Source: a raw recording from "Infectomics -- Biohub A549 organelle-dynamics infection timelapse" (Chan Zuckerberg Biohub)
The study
The archive films live A549 human lung adenocarcinoma cells carrying a fluorescent organelle reporter, in 3D over time on a combined label-free and light-sheet microscope, in uninfected, Zika-infected and Dengue-infected conditions. With this marker, uninfected and Dengue (MOI 5) wells were filmed.

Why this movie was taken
It is one of 12 uninfected control fields (wells B1 and B4), with no virus or vehicle added. It was not chosen for what it shows. Top panel: fluorescence, green = TOMM20 (mitochondria), a projection that may not span the whole cell depth, shown with gamma 0.7 and fixed contrast; the brightest parts can saturate. A viral sensor (magenta) is listed, but this well shows only background, so its cells appear to lack it. Bottom panel: label-free phase of the same field, one plane. There are 50 frames, 28 min apart, from 4.5 to 27.37 h after the plate's other wells were infected; 0.189 µm per pixel (each full-size panel about 167 µm wide). Bleaching, drift and focus are not corrected. Fields from one well may overlap.

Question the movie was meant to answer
How do the mitochondria, and the cells' shape, position and number, behave over about 23 h without virus, as a baseline for the infected wells?

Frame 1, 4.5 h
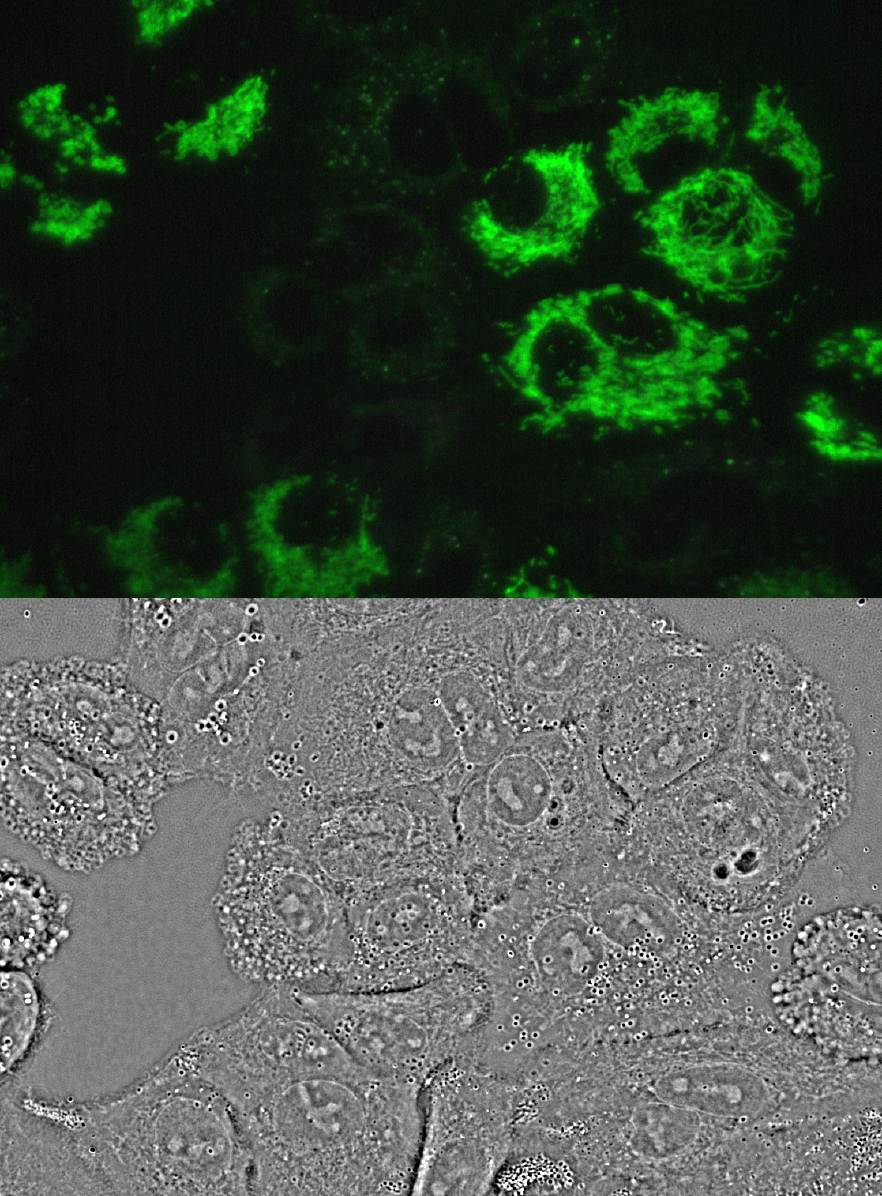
These A549 cells form an epithelial-like sheet around patches of bare substrate, and nearly all look to be in interphase: their flat nuclei hold intact nucleoli and none shows condensed chromosomes. Each cell relies on mitochondria for ATP, metabolism and innate antiviral signalling. TOMM20 is the outer-membrane receptor that helps bring nucleus-encoded proteins into the organelle, so the reporter outlines mitochondrial shape and position but does not measure membrane potential or respiration.

Mitochondria are known to move along microtubules while fusing and dividing, and here they crowd around the nuclei, thinning toward the cell margins. One cell carries long threads across and around its nucleus, and the network bends around round inclusions, probably vacuoles or engulfed material, that phase also shows. Just below it, one mitochondrial mass surrounds two nuclei, either a binucleate cell or two closely pressed neighbours. A reporter-dim cell near the top raises the same question, with two nuclei side by side inside one dim halo. Many neighbours with normal-looking nuclei are almost dark, which most likely means uneven reporter expression rather than missing mitochondria.

Some cells at the sheet's free edges are thicker and granular, and the TOMM20-positive ones among them hold coarse, bead-like mitochondria, perhaps because they are retracted or stressed. Most cells are well spread, so the population looks viable. With no virus added, the movie tests how far networks, migration and cell number change on their own.

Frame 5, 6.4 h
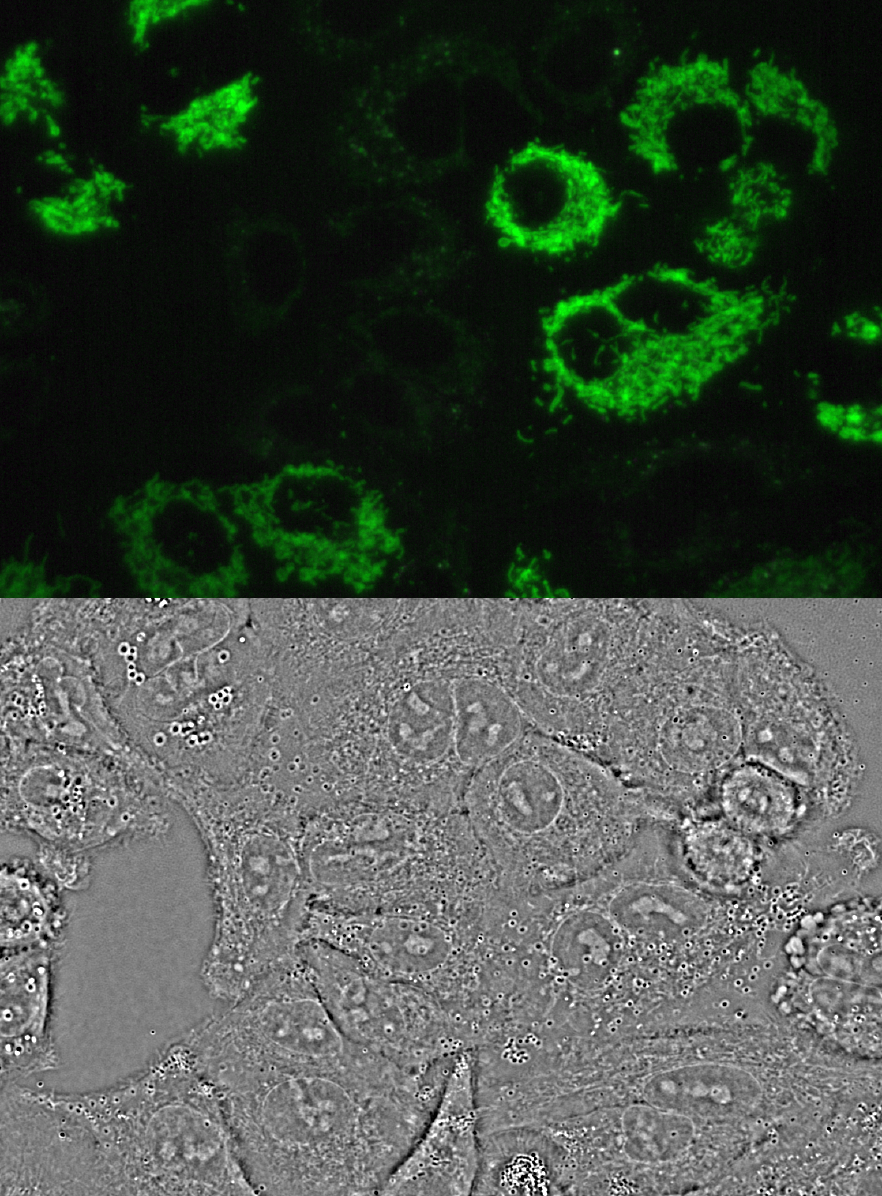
The thread-rich cell divides, the first mitosis visible here and evidence that this uninfected sheet is cycling. It stays spread until 5.4 h, then by 5.9 h rounds up, as cells do when cortical actomyosin tension rises and adhesion loosens. Its mitochondria surround a central cleared zone, probably excluded by chromosomes and spindle. By 6.4 h two small, still-rounded daughters lie side by side, each with a similar mitochondrial mass. Cells cannot build mitochondria from scratch, so both must inherit some. The daughters' mitochondria look shorter, consistent with the CDK1-driven Drp1 fission known from other cells, though crowding in rounded cells could mimic this.

Its neighbour's mitochondrial crescent closes into a ring around the nucleus, while the two-nucleus mass stays intact, favouring a binucleate cell without proving it. Granular cells beside the bare gap flatten and spread, and two of them come up against the main sheet; this suggests that their earlier thickness was a reversible, retracted state rather than death.

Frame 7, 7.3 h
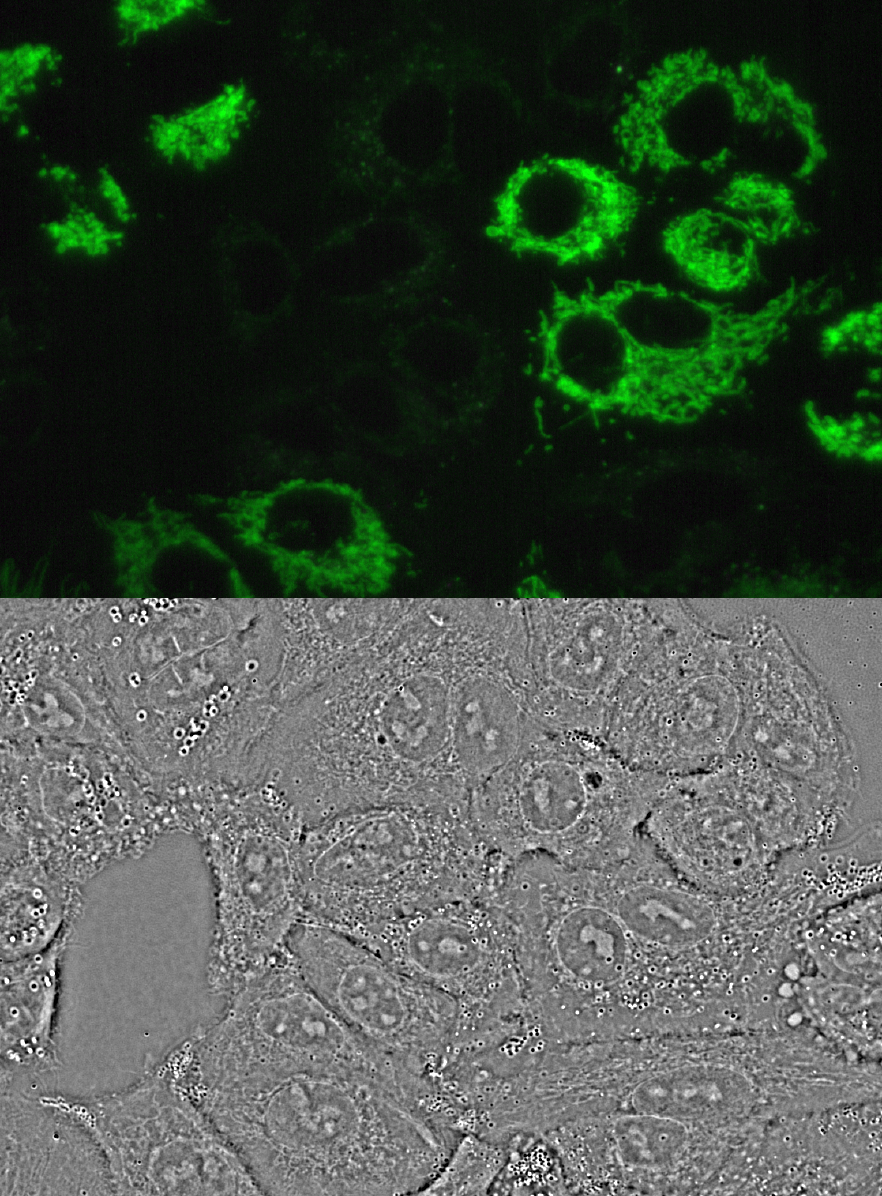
The two daughters leave mitosis and rejoin the sheet quickly: by 6.8 h both have flattened and spread, and by 7.3 h the lower one shows a nucleus with nucleolus-like bodies. This fits adhesions re-forming as mitotic cortical tension falls, while nuclear envelopes and nucleoli reassemble.

Their compact mitochondria open into curved threads that wrap the lower daughter's nucleus. In other cells, fusion outpaces Drp1-driven fission after mitosis; here unpacking during spreading could also reveal threads already present. The lower daughter now shows more mitochondrial area, so the equal split suggested earlier is uncertain. Unequal spreading or projection depth could explain this, and the short interval argues against much new mitochondrial synthesis.

The two-nucleus mass stays together but sends a looser tail of mitochondria toward the granular neighbour, probably along microtubules. That neighbour loses much of its blebbed margin, while cells bordering the bare gap close its upper corner, consistent with continued spreading in a viable sheet.

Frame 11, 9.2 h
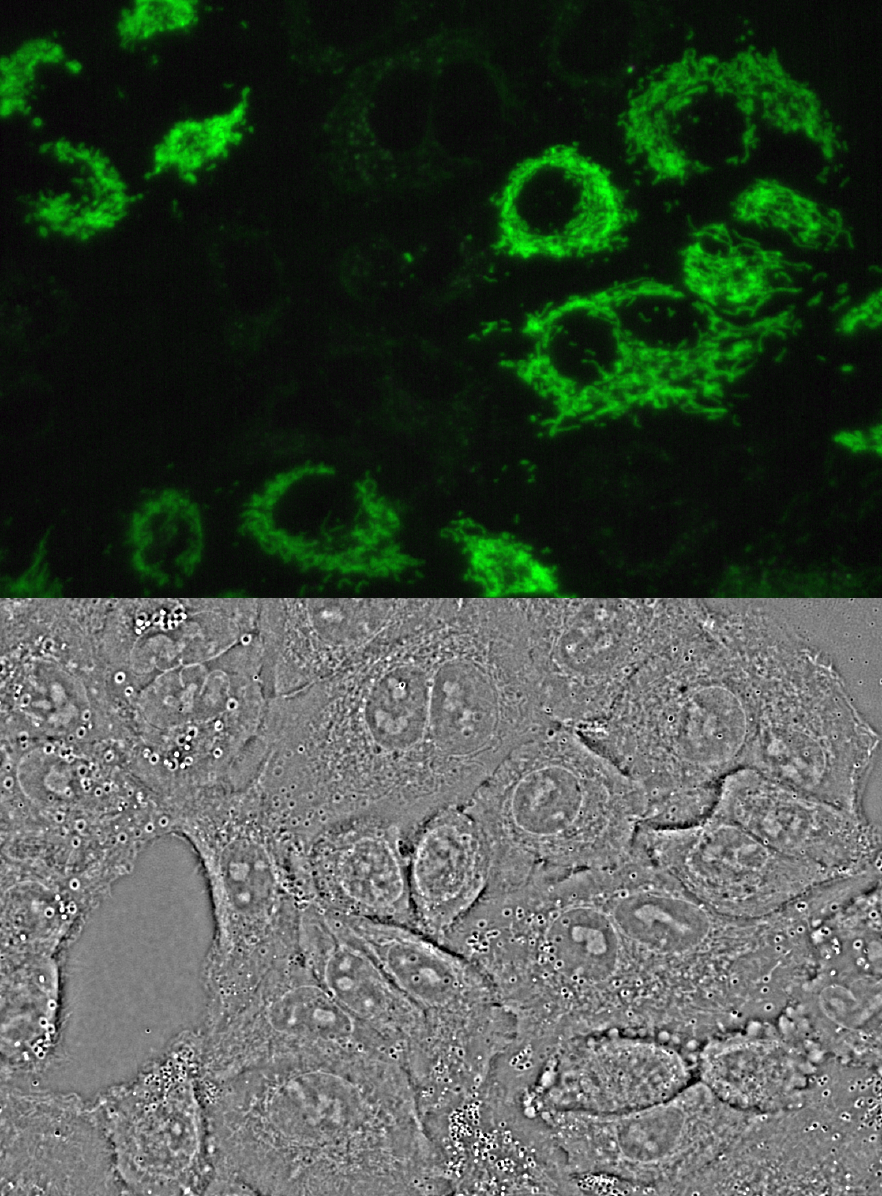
The sheet is now proliferating: two nearly reporter-dark cells divide. One, near the bare gap, becomes granular and loses its clear nuclear outline by 7.8 h, rounds by 8.2 h, splits by 8.7 h and has two flattening daughters with visible nuclei by 9.2 h. The other, long and flat, pulls in at 8.2 h, rounds at 8.7 h and is a furrowed, blebbing pair by 9.2 h. In other cells such blebs vent cortical pressure during cytokinesis, so here they need not signal death. A TOMM20-positive cell below the gap also rounds by 8.2 h, its network broken into short, scattered pieces. At 8.7 h it is smaller and pressed against a second rounded body at the field's edge, and by 9.2 h it flattens with a mitochondrial ring around its nucleus; it almost certainly divided, with its sister mostly out of view.

The first division's daughters keep spreading and show longer, looser threads, consistent with continued post-mitotic fusion, though flattening also makes threads easier to resolve. The two-nucleus cell extends its mitochondrial tail until 8.7 h, then partly withdraws it, suggesting reversible transport or a change in cell shape.

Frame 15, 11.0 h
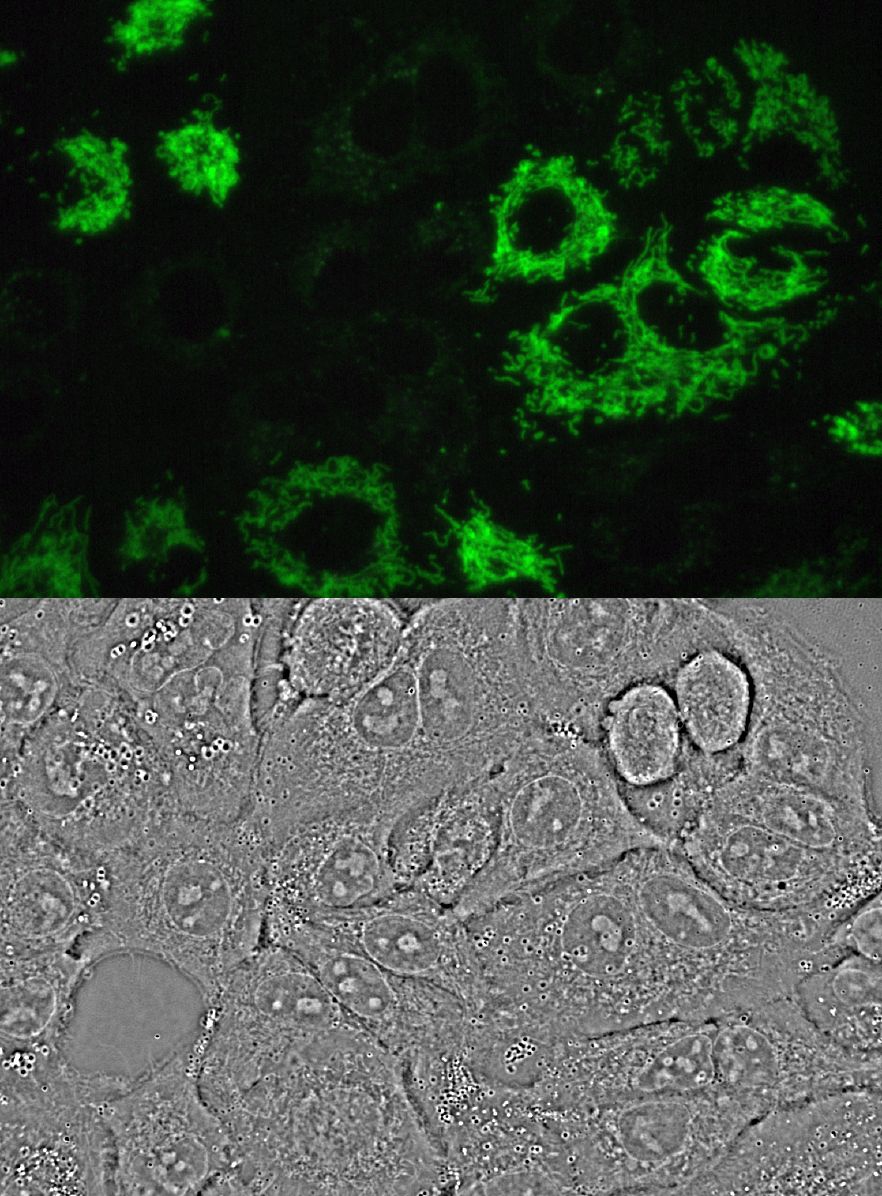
A second TOMM20-bright cell passes through mitosis in full view, giving a clearer picture of how mitochondria are shared. Still spread at 10.1 h, with its network around the nucleus, it is a smooth sphere by 10.6 h and two rounded daughters by 11.0 h. Its mitochondria become short, separate pieces scattered through the sphere, and both daughters receive a set. This strengthens the case for mitotic fission, because the pieces look discrete rather than merely crowded; dispersal would favour roughly even inheritance. The dimming probably reflects a tall cell exceeding the projection depth, not TOMM20 loss.

Two more cells round up. At the sheet's lower left, at the field's edge, a TOMM20-positive cell stands on retraction fibres at 9.6 h, its long threads briefly gone, and is flat with threads again by 10.6 h, probably a mitosis mostly out of view. At the top, a reporter-dark cell rounds by 11.0 h, probably entering mitosis. The earlier blebbing pair flattens by 10.1 h and now shows two nuclei, confirming that those blebs were not death. The first division's daughters keep long threads, bent around their nuclei.

The bare gap shrinks by more than half, from about 810 to 340 µm², as bordering cells advance, by crawling, edge contraction or both. The two-nucleus cell shows no boundary between its nuclei, further favouring binucleation.

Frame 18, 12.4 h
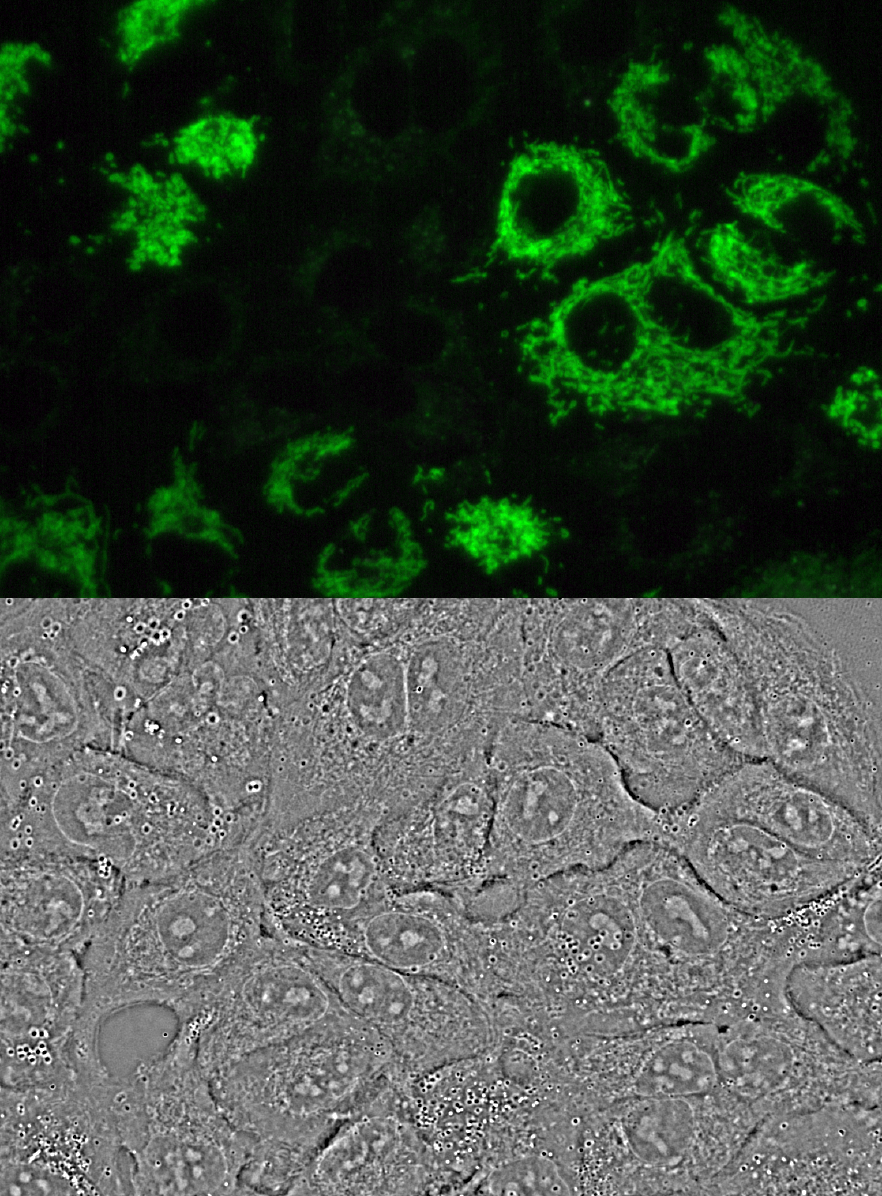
A third TOMM20-positive cell, just below the gap's lower margin, completes mitosis quickly. Its nuclear outline was already unclear at 11.0 h while its long mitochondrial network remained spread; by 11.5 h it is a sphere with short, dispersed mitochondria. Two rounded daughters stand apart by 12.0 h, and by 12.4 h both flatten, with mitochondria gathered in crescents beside re-forming nuclei. Repeating this dispersal supports regulated mitotic fission and partitioning. The second division's daughters also flatten and regain dense, longer mitochondria, so their earlier dimness was indeed mostly geometric.

The reporter-dark cell at the top blebs and divides by 11.5 h, confirming the suspected mitosis; its progeny are flat by 12.4 h. The gap closes fastest after 12.0 h, from about 230 to 85 µm² in one interval, as nearby daughters spread, perhaps easing tension or pushing the sheet forward.

One vacuole-rich cell at the left, among the granular cells that spread early on, still carries the coarse, blob-like mitochondria it had when retracted. It draws in at 11.5 h and respreads by 12.0 h with its nucleus and nucleoli intact, so this was not mitosis. Its mitochondria shift from a crescent beside the nucleus into a broad patch, which the change in cell shape and height could explain without new fragmentation.

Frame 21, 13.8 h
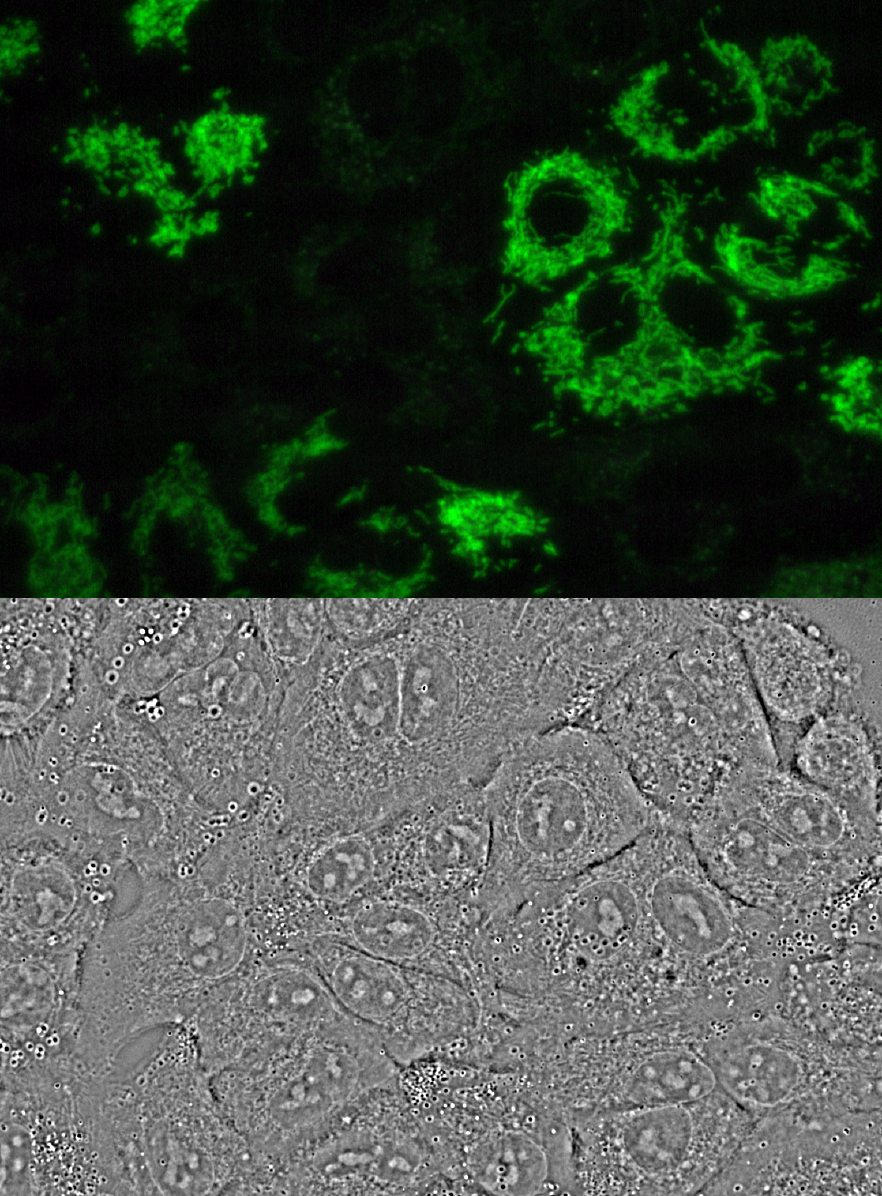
A fourth TOMM20-positive cell divides, this time at the sheet's free edge beside bare substrate. It stays spread through 12.9 h, is a sphere by 13.4 h and two compact daughters by 13.8 h, so loss of some neighbour contacts does not prevent division. Its mitochondria again become small, dispersed pieces and both daughters inherit a set, further supporting regulated mitotic fission. The upper daughter shows more signal, but their differing heights prevent a test of equal sharing.

Earlier daughters keep long mitochondria around their nuclei, and the two-nucleus cell retains one continuous network, as expected for binucleation. The coarse mitochondria at the left persist and spread into irregular clusters while nearby nuclei stay intact, so they do not foreshadow rapid death.

The gap narrows to a slit, but a small opening lies above it, suggesting that migration and tension redistribute space. At the upper left, a cell draws in, leaving fine retraction fibres; its visible nucleoli leave mitotic entry uncertain.

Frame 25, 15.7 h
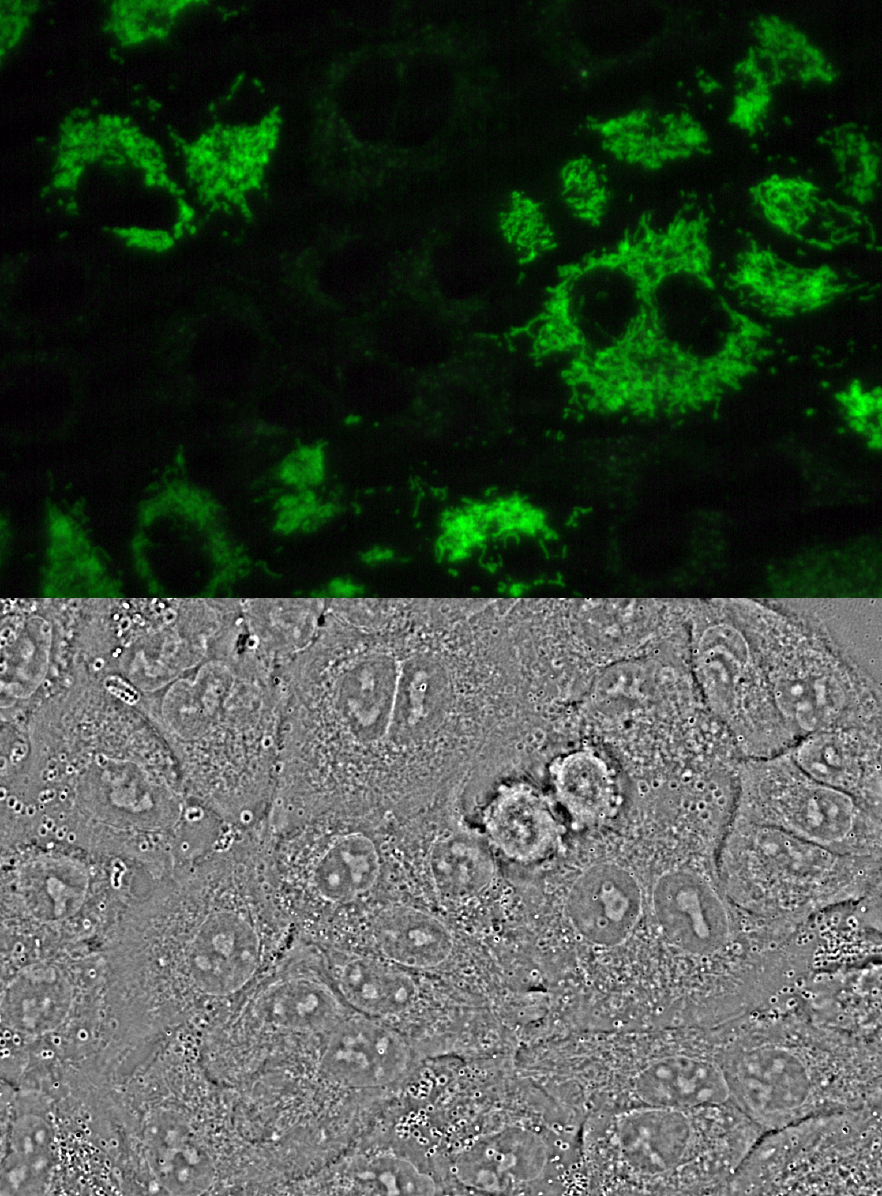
A fifth TOMM20-positive cell divides, beside the binucleate cell, and mitosis remodels its network abruptly. At 14.8 h the cell is still flat, with an intact nucleus inside a dense mitochondrial ring. By 15.2 h it has drawn in and lost its nuclear outline, and its ring has broken into short, separate pieces around a smaller, irregular clearing, probably held open by chromosomes and spindle. By 15.7 h two rounded, blebbing daughters each hold a compact set. The binucleate neighbour keeps long threads throughout, so focus alone cannot explain the fragmentation, which favours regulated mitotic fission. Its mitochondria broaden toward the dividing cell, perhaps as it spreads into the freed space.

The free-edge daughters flatten and show nucleoli, as after earlier divisions. The coarse mitochondria at the left gather into a more continuous arc around the nucleus, suggesting reversible remodelling. The retracted upper-left cell keeps its nucleoli without dividing, so it was probably not entering mitosis. The remaining small openings are no longer distinct, probably covered by thin lamellae.

